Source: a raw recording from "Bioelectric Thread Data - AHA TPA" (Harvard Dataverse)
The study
Bioelectric threads are fibrin threads seeded with human iPSC-derived cardiomyocytes (WTC-GCaMP6f line), meant to carry excitation between pieces of heart tissue. Here they were stitched as sutures into the left ventricle of an isolated, Langendorff-perfused healthy rat heart.

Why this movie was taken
The collection tests delivery of threads by suturing. One heart received three sutures in turn, with repeated paced and unpaced trials, so trials are not independent. This trial is suture 3 with no stimuli on the trigger channel; the view, "OtherSide", is inferred. Left: raw fluorescence, grey, inferred to be the green camera. Right: dF/F, 0-10%, square-root scale, black-purple-orange-pale yellow, against a running 4 s resting baseline, lightly smoothed, damped in dim areas. The channel mixes GCaMP6f calcium (human cells only) with a weak rat-heart di-4-ANEPPS voltage signal (1-2%, brightening on depolarisation). About 33 µm per pixel before 3x enlargement. 546 frames of 30 ms, each averaged from 1 ms frames, cover the whole recording, 0-16.38 s. Motion is uncorrected: flicker at edges and texture may be movement, and glow beside tissue scattered light. Use of a contraction blocker is not recorded.

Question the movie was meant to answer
Without pacing, does fluorescence change in the suture or the heart, where and when, and could movement explain it?

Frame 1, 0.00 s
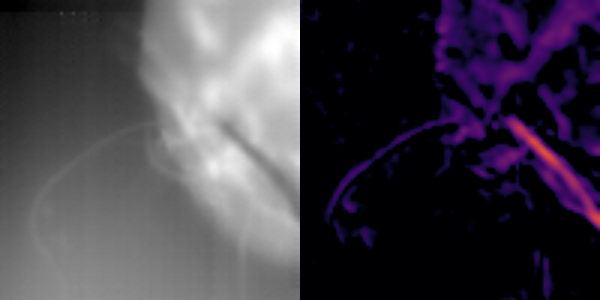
The system is an isolated rat heart, kept alive by perfusate driven backward through the aorta into its coronary arteries, with a fibrin thread of human iPSC-derived cardiomyocytes sutured into its left ventricle. In a healthy heart, pacemaker-triggered action potentials spread between myocytes through gap junctions, and the calcium released inside each cell drives contraction. Human cells excited the same way would report their calcium rise through GCaMP6f; rat myocytes carry only the weak di-4-ANEPPS voltage signal. With no pacing, the trial asks whether the thread fires by itself or with the host. Matching rhythms alone would not prove coupling, because each beat also tugs the thread.

The heart appears to be caught partway through a mechanical displacement. The strongest change follows a dark, straight, rod-like feature across the ventricle, possibly an electrode or needle, where a slight shift would uncover brighter muscle and mimic a rise in fluorescence. A faint loop outside the heart, probably the free thread, changes along a narrow line, as a moving edge would, though GCaMP6f calcium in its cells remains possible. The patchy ventricular signal follows surface texture, so it could mix depolarisation with motion. One frame cannot establish a beat or its rhythm.

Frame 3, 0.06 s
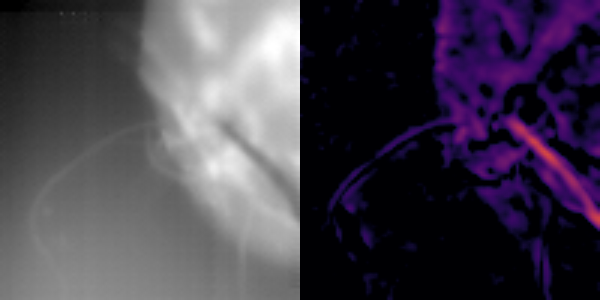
The ventricle brightens weakly and more evenly over these 60 ms. Separate patches toward the base of the suture merge into a broader sheet, and new faint signal appears in the muscle below the suture entry. Meanwhile the rod-like feature hardly changes, so a further shift of the rod alone does not explain the spread.

This is unlikely to be di-4-ANEPPS reporting depolarisation of rat myocytes. In healthy rat ventricle, excitation typically crosses a few millimetres in about 10 ms, faster than these frames resolve, so an action potential should appear as an abrupt rise across the muscle, not as gradual filling. The wall is just leaving an inner position and starting to move outward, and the bath brightens slightly too, so early movement with a small overall brightness drift is the simpler reading.

The free loop shows paired narrow lines rather than a filled strand, which favours slight displacement over a GCaMP6f calcium rise in its human cells. Neither a thread beat nor coupling is shown yet.

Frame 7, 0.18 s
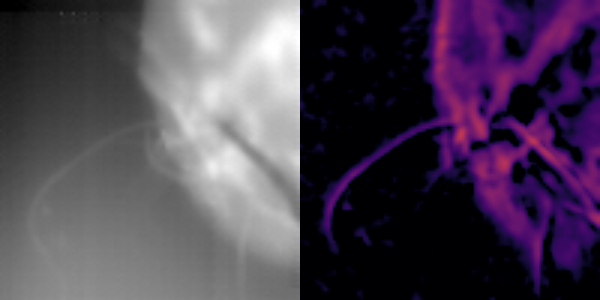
The ventricular wall swings outward, and the suture and thread go with it. Most of the movement is over by about 0.12 s and the outer limit comes near 0.15 s, which is the same course the brightening takes at the suture entry and the adjacent margin. The rod-like feature shifts outward in step with the muscle, so its weakening line and the brightening margin are probably two signs of one displacement.

The free loop fills in from paired lines to a single strand, as does the strand hanging below the ventricle. The loop has itself moved outward over these frames, so it now lies where the resting baseline was dark. That supports edge motion; a GCaMP6f calcium rise in the human cells could lie beneath it but is not needed to explain the change.

Rat ventricular action potentials usually rise within milliseconds and are brief, so this gradual, sustained brightening is poorly explained by di-4-ANEPPS voltage. Whether the swing is contraction, recoil or passive rocking of the whole heart cannot be told from one excursion, and whether the host triggers the thread remains unresolved.

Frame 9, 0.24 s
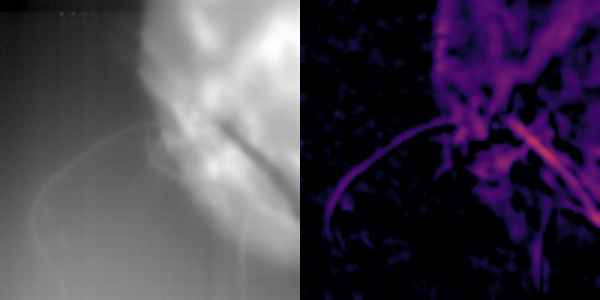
The rat ventricle probably depolarises at 0.21 s. For about one 30 ms frame the muscle brightens evenly, filling patches that had been below baseline, and by 0.24 s the fill has gone. It rises by roughly 1% in the muscle while the bath does not change, which fits di-4-ANEPPS, and its brevity fits the short action potential of rat ventricle. No wavefront is resolved, because excitation should cross this field within one frame.

The wall has meanwhile left its outer position and begun to swing inward, so the margin below the suture entry dims as the fill ends. The line along the rod-like feature strengthens and widens at the same time. This feature moves with the wall rather than staying still while muscle slides past it, so its line mainly reports where the wall is.

The free loop keeps a continuous strand and fades less than the margin, with no step at the fill. A swinging thread that trails the wall would look like this, and so could raised GCaMP6f calcium, but nothing here requires it. Whether the depolarisation reached the human cells is not shown.

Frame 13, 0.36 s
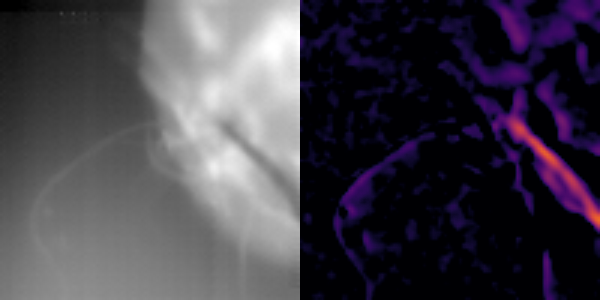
The ventricle swings inward after the depolarisation at 0.21 s and turns at its inner limit near 0.33 s, about 0.12 s after the fill. The muscle also narrows slightly between 0.24 and 0.30 s, the delay expected if rat myocytes release calcium and then shorten, so contraction probably contributes to this movement. The broad signal collapses mostly by 0.30 s because the wall has withdrawn from the margin, and it then barely changes because the swing is turning rather than because the heart is at rest. The first frame at 0.00 s was close to the same inner position.

The line along the rod-like feature is strongest at this inner limit. That feature moves with the wall, so the line marks places it has uncovered by shifting, not muscle that slides beneath a fixed shadow.

The free loop does not simply fade in place. Its signal splits into paired lines by 0.30 s, then favours the inner side, while the lower limb appears. The thread therefore follows the wall inward, and no GCaMP6f transient can be separated from that movement. Human-cell excitation remains unproven.

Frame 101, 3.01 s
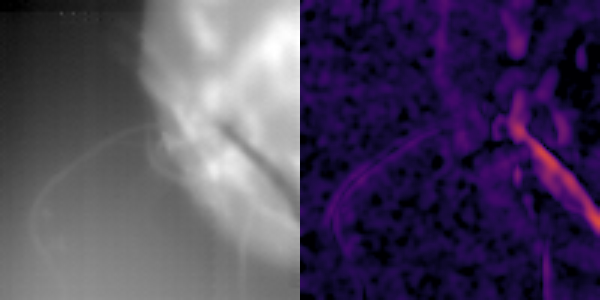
The rat ventricle keeps depolarising unpaced at a steady rate, but the swing of the wall does not keep step with it. Brief muscle-wide di-4-ANEPPS brightenings recur about every 0.33 s from 0.21 s to 2.83 s, or about 184 beats per minute. That is slower than the 313 beats per minute reported for another spontaneously beating isolated rat heart (PMC3953749), but a plausible rhythm from its own pacemaker, although the site of origin is not visible.

The wall swings slightly faster over the same time, about every 0.30 s. Its inner turning point came 0.12 s after the first depolarisation, yet by 2.77 s it comes just before one. At 2.83 s the muscle fills evenly while the wall is already moving outward, toward the outer limit it reaches at 2.89 s before returning by 3.01 s. Much of the swing is therefore not the contraction of that beat; the whole heart rocking on its cannula is a likely guess.

The free loop follows the swing, gaining on its outer side at the outer limit and its inner side at the inner one. The wall more likely drags the thread than excites it. No independent thread rhythm appears, and coupling remains unproven.

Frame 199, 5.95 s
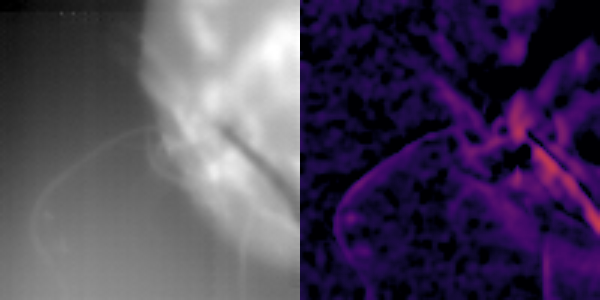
The ventricle still depolarises about every 0.33 s, while its swing has become uneven. The swing is widest around 3.8 to 4.4 s, then breaks into smaller excursions only 0.21 to 0.24 s apart near 5 s. An uneven swing on a steady electrical rhythm points to mechanics, such as rocking of the suspended heart, rather than to premature beats.

The wall moves outward to 5.68 s and starts back, then pauses about midway as the muscle fills evenly at 5.77 to 5.80 s, and goes on inward to 5.92 s. The fill lies about 0.32 s after the previous one, so the 0.36 s between matching wall positions does not mean that the heart has slowed. The inward movement after the fill may include contraction, since the muscle also narrows slightly, but the fast return before it comes too early for this depolarisation. Over these three seconds the whole heart has also crept slowly toward the hanging strand, by about as much as one full swing.

The free loop shifts outward and inward with the wall, as a tugged thread would. No separate GCaMP6f transient is distinguishable, although a small one could be hidden.

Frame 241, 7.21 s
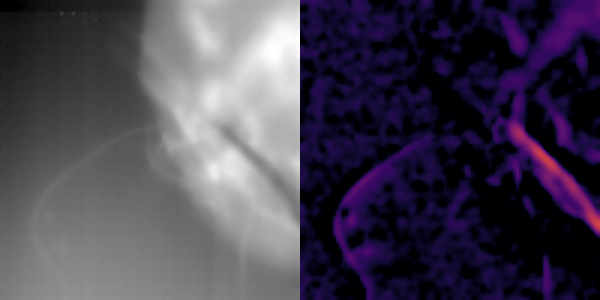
The rat ventricle depolarises at 7.06 s and its wall then swings inward. The muscle fills evenly for one frame at 7.06 s, including the upper ventricle, and by 7.09 s the fill has gone. The wall had moved outward from 6.85 to 6.91 s, held to about 6.97 s and already eased inward by 7.03 s; it now goes on to its inner limit near 7.15 s, and the muscle narrows slightly on the way. Contraction probably adds to an inward swing that was already under way. By 7.21 s the wall is drifting outward again, so the dimmed margin reflects its position and not a state of rest.

The electrical rhythm since 5.95 s stays close to 0.33 s, apart from one interval of about 0.29 s ending at 6.07 s. The swing instead shrinks to small excursions about 0.2 s apart near 6.3 s before widening again, and the slow creep of the heart briefly reverses between about 6.6 and 7.0 s.

The free loop gains on its outer side during the outward hold and on its inner side after the return. This sideways switch favours tugging over a GCaMP6f calcium rise. Independent firing and coupling remain unproven.

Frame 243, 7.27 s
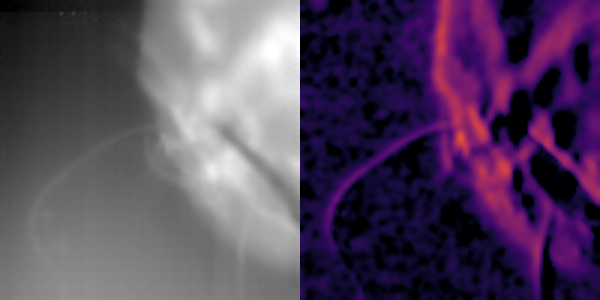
The ventricle swings outward from its inner position, from 7.21 to 7.27 s, without any new depolarisation. It last filled at 7.06 s, so this movement comes 0.15 to 0.21 s later, when the brief action potential of rat ventricle should be over and the muscle relaxing. Relaxation, recoil or rocking of the whole heart fits better than the start of a contraction.

Movement accounts for the signal. The outer margin and suture entry gain while inner muscle drops below baseline in patches, and the gain beside the rod-like feature switches flanks as that feature moves out with the wall. No even fill of the muscle appears at either end of the interval. Halfway through, the rod-like feature and the loop show both positions at once, probably averaging across the fast shift. The outward position was last reached about 0.36 s earlier, but the swing alone is a poor measure of heart rate.

The free loop moves outward and its lower limb fades as the upper limb strengthens, which fits the wall tugging the thread better than a shared GCaMP6f calcium rise.

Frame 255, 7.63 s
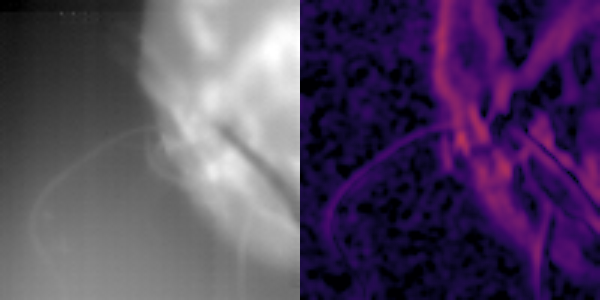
The rat ventricle depolarises again at 7.39 s, 0.33 s after the last time. The muscle brightens evenly for one frame, filling patches that were below baseline in the outward position, and the fill has gone before the wall reaches its inner limit near 7.51 s. The similar wall position at 7.63 s lacks this fill, so displacement alone does not explain it; a brief di-4-ANEPPS signal does.

The wall stays outward through 7.33 s, has begun inward by 7.39 s and continues for about 0.12 s afterwards, with a slight narrowing of the muscle. That is the order expected when depolarisation leads to calcium release and shortening, although rocking of the heart probably carries part of the movement. By 7.63 s the wall is outward again, and both flanks of the rod-like feature are bright, probably because this exposure spans a fast shift.

The free loop keeps gaining outside and losing inside until 7.33 s, after the wall has plateaued, as a thread lagging through fluid would. No separate GCaMP6f transient is resolved.

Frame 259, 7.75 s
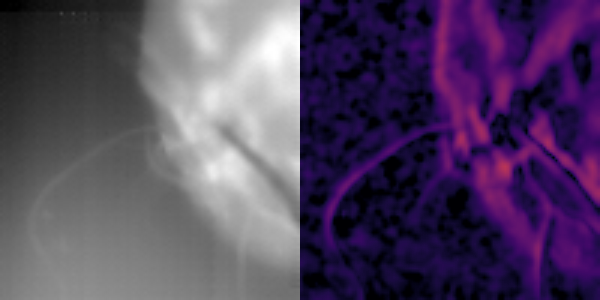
The rat ventricle depolarises at 7.72 s, once more 0.33 s after the previous fill. The muscle brightens briefly and evenly while the wall hardly moves, filling patches that were below baseline. The wall holds its outward position from 7.66 s to 7.72 s, with the flanks of the rod-like feature barely changing, and shifts only slightly by 7.75 s, when the fill has already faded. A one-frame rise confined to muscle, with little change in the bath, is hard to explain by illumination flicker, and its regular return fits a di-4-ANEPPS signal from an unpaced rhythm.

The outward hold therefore precedes or accompanies this depolarisation, so here it is probably relaxed or filled muscle rather than contraction. That need not hold for every cycle, because at 2.83 s the same depolarisation fell while the wall was moving outward.

The free loop brightens on its outer side through 7.69 s, then holds without a clear step at the fill. A second faint limb appears below the suture, probably also tugged. No separate GCaMP6f transient is resolved, so the human cells show no sign of answering this depolarisation.

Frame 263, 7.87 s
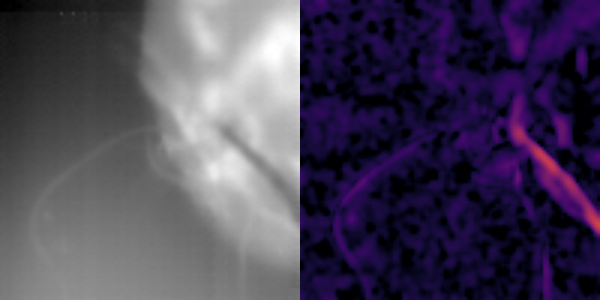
The ventricle leaves its outward position and swings inward, a change repolarisation alone cannot explain because muscle on one flank of the rod-like feature gains as the other falls. That feature shifts with the wall mostly by 7.81 s, while the margin and suture entry fade toward baseline more gradually through 7.87 s.

This movement follows the depolarisation at 7.72 s within roughly 30 to 150 ms, and the muscle narrows slightly within the first 90 ms. That is the order expected if rat myocytes depolarise, release calcium and then shorten. The narrowing is small compared with the swing. Near 2.8 s a depolarisation fell while the wall moved outward, so the swing itself is not a reliable marker of contraction; in this cycle shortening and rocking of the heart probably act in the same direction.

The free loop shows both sides at 7.84 s and mainly its inner side by 7.87 s, after the wall has moved. Such a lag fits a thread dragged through fluid; no separate GCaMP6f transient is distinguishable.

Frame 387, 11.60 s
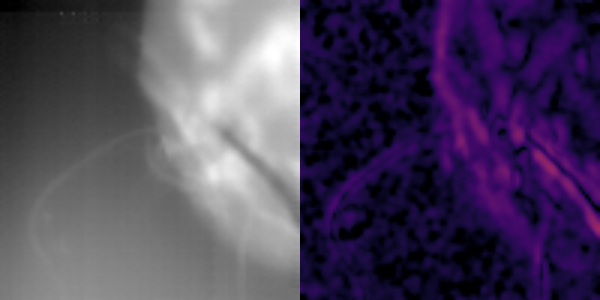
The rat ventricle still depolarises about every 0.33 s, while the swing of the wall has shrunk and lost its even pattern. After wide swings around 9 to 9.9 s, the wall stays mostly outward near 11.3 s, making only a shallow inward movement that peaks around 11.33 s. Both flanks of the rod-like feature brighten, without the near-complete switch seen at 7.87 s. The wall stays outward through 11.54 s, and at 11.60 s another inward movement begins.

The even muscle brightening at 11.33 s falls on the regular beat and fades by 11.36 s. A premature beat is therefore not the reason for the shallow excursion. The muscle narrows slightly over the next 60 to 90 ms, as after other fills, even though no full inward swing follows. Contraction thus probably continues while the rocking of the whole heart happens to be small; a weaker beat is not excluded.

The free loop becomes fainter during the fill and regains its outer side afterwards, so it shows no matching GCaMP6f rise.

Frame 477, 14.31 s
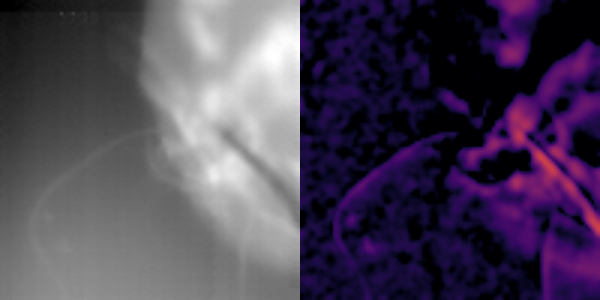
The rat ventricle depolarises on its regular rhythm at 13.95 and about 14.26 s, yet a weak excursion of the wall follows the first and a strong one accompanies the second. The wall dips only shallowly inward near 14.07 s, brightening both flanks of the rod-like feature, then moves fully outward by 14.19 s and swings deeply inward between 14.25 and 14.31 s.

The interval between these fills is close to 0.33 s, so a premature beat is not the cause. Alternating calcium release could still vary the force, but the muscle narrows slightly after both fills, and the deep swing has already begun by the time of the second one. The changing depth therefore more likely comes from rocking of the heart that drifts in and out of step with the beat. Broad dimming of the upper ventricle at 14.31 s may combine repolarisation with displacement.

The free loop gains outside, then inside, with the wall. No independent GCaMP6f transient is distinguishable.

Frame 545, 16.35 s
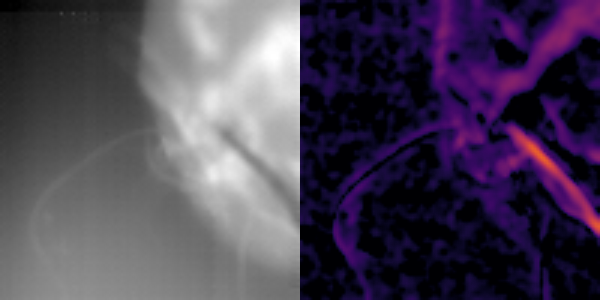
The rat ventricle depolarises for the last time in this recording at 16.23 s, on the same 0.33 s rhythm, with the wall far into a full inward swing. The wall drifts outward from its inner position at 15.99 s, reaches its outer limit near 16.14 s, holds to 16.17 s, and is well inward by 16.23 s, when the upper and inner muscle fill for one frame. The fill can be told from the swing by its regular timing and by its spread through muscle well away from moving edges. By 16.35 s the wall is drifting outward again.

Most of this inward movement came before the depolarisation, so it cannot be the contraction of that beat, whereas at 7.72 s the inward swing followed it. Neither wall position therefore marks contraction throughout. The muscle still narrows slightly after the fill. The slow creep of the whole heart reversed by a small step between about 14.6 and 15.0 s, which probably changed the apparent resting position since then.

The free loop gains outside during the hold, then splits into paired lines as the wall returns. Across the sampled beats, tugging explains this best; neither independent GCaMP6f firing nor coupling is shown, though small transients could be hidden.

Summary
In this isolated heart, the rat ventricle depolarises on its own about every 0.33 s (184 beats per minute) from 0.21 to 16.23 s. Each depolarisation appears as a muscle-wide di-4-ANEPPS brightening of about 1%, lasting one or two frames. The intervals are nearly constant; one, ending at 6.07 s, is about 0.04 s short. In most beats the muscle then narrows slightly over about 60 to 90 ms, as expected of excitation leading to contraction. A larger inward and outward swing of the whole wall overlies this. It has nearly the same average rate but drifts in and out of step: the inner turning point came 0.12 s after the depolarisation at first, and just before one at 2.83 s. Its depth also varies, being wide near 4, 9.5 and 13 s and small near 6.3 and 11.5 s, so neither wall position marks contraction throughout. The rod-like feature rides with the wall. The free loop switches sides with the wall, lagging slightly, without a distinguishable GCaMP6f transient.

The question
Largely answered for the heart, partly for the suture. Without pacing, the ventricle changes in two ways. Brief even fills, as at 7.39, 7.72 and 11.33 s, recur regularly in muscle but not in the bath or the loop, so neither movement nor lamp flicker explains them well; they most probably report depolarisation. The larger changes at the margin, the suture entry, the rod-like feature and the loop are explained by movement, since gains on one side pair with losses on the other (0.18–0.36, 7.21–7.27 and 7.75–7.87 s). In a paced trial of the same suture, in another view, the thread brightened by about 30% and decayed over some 0.3 s; nothing like that is seen in the free loop here. Slow transients well below about 10–20% of the loop's own signal, or fast ones in step with the swing, would be hidden, and it is unknown whether the visible loop carries living human cells. Neither independent thread firing nor coupling is shown.

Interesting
First, electrical rhythm and wall movement separate: depolarisation stays regular while swings shrink near 11.3 s and alternate in depth near 14.1 s. Premature beats are therefore not the cause. Rocking of the heart on its cannula near its own natural frequency is my leading guess; atrial beats or perfusion pulses are alternatives. I am confident of the separation, not the cause. Recording pressure and ECG, and steadying the heart, would test it.

Second, the whole heart creeps slowly across the field, by more than twice a typical swing, and steps back briefly at about 6.6–7.0 and 14.6–15.0 s. These steps probably explain why the wall seems to dwell in different positions against a running baseline. Confidence is good for the creep and moderate for that explanation; changed filling or settling of the mount could cause it.

Third, the loop trails the wall by roughly 20 ms, which suggests fluid drag and cyclic bending of any human cells in it. Confidence is moderate for the lag and low for any cellular effect. Tracking thread strain, then comparing calcium before and after contraction block, with a calcium-insensitive reference dye, would separate stretch from excitation.

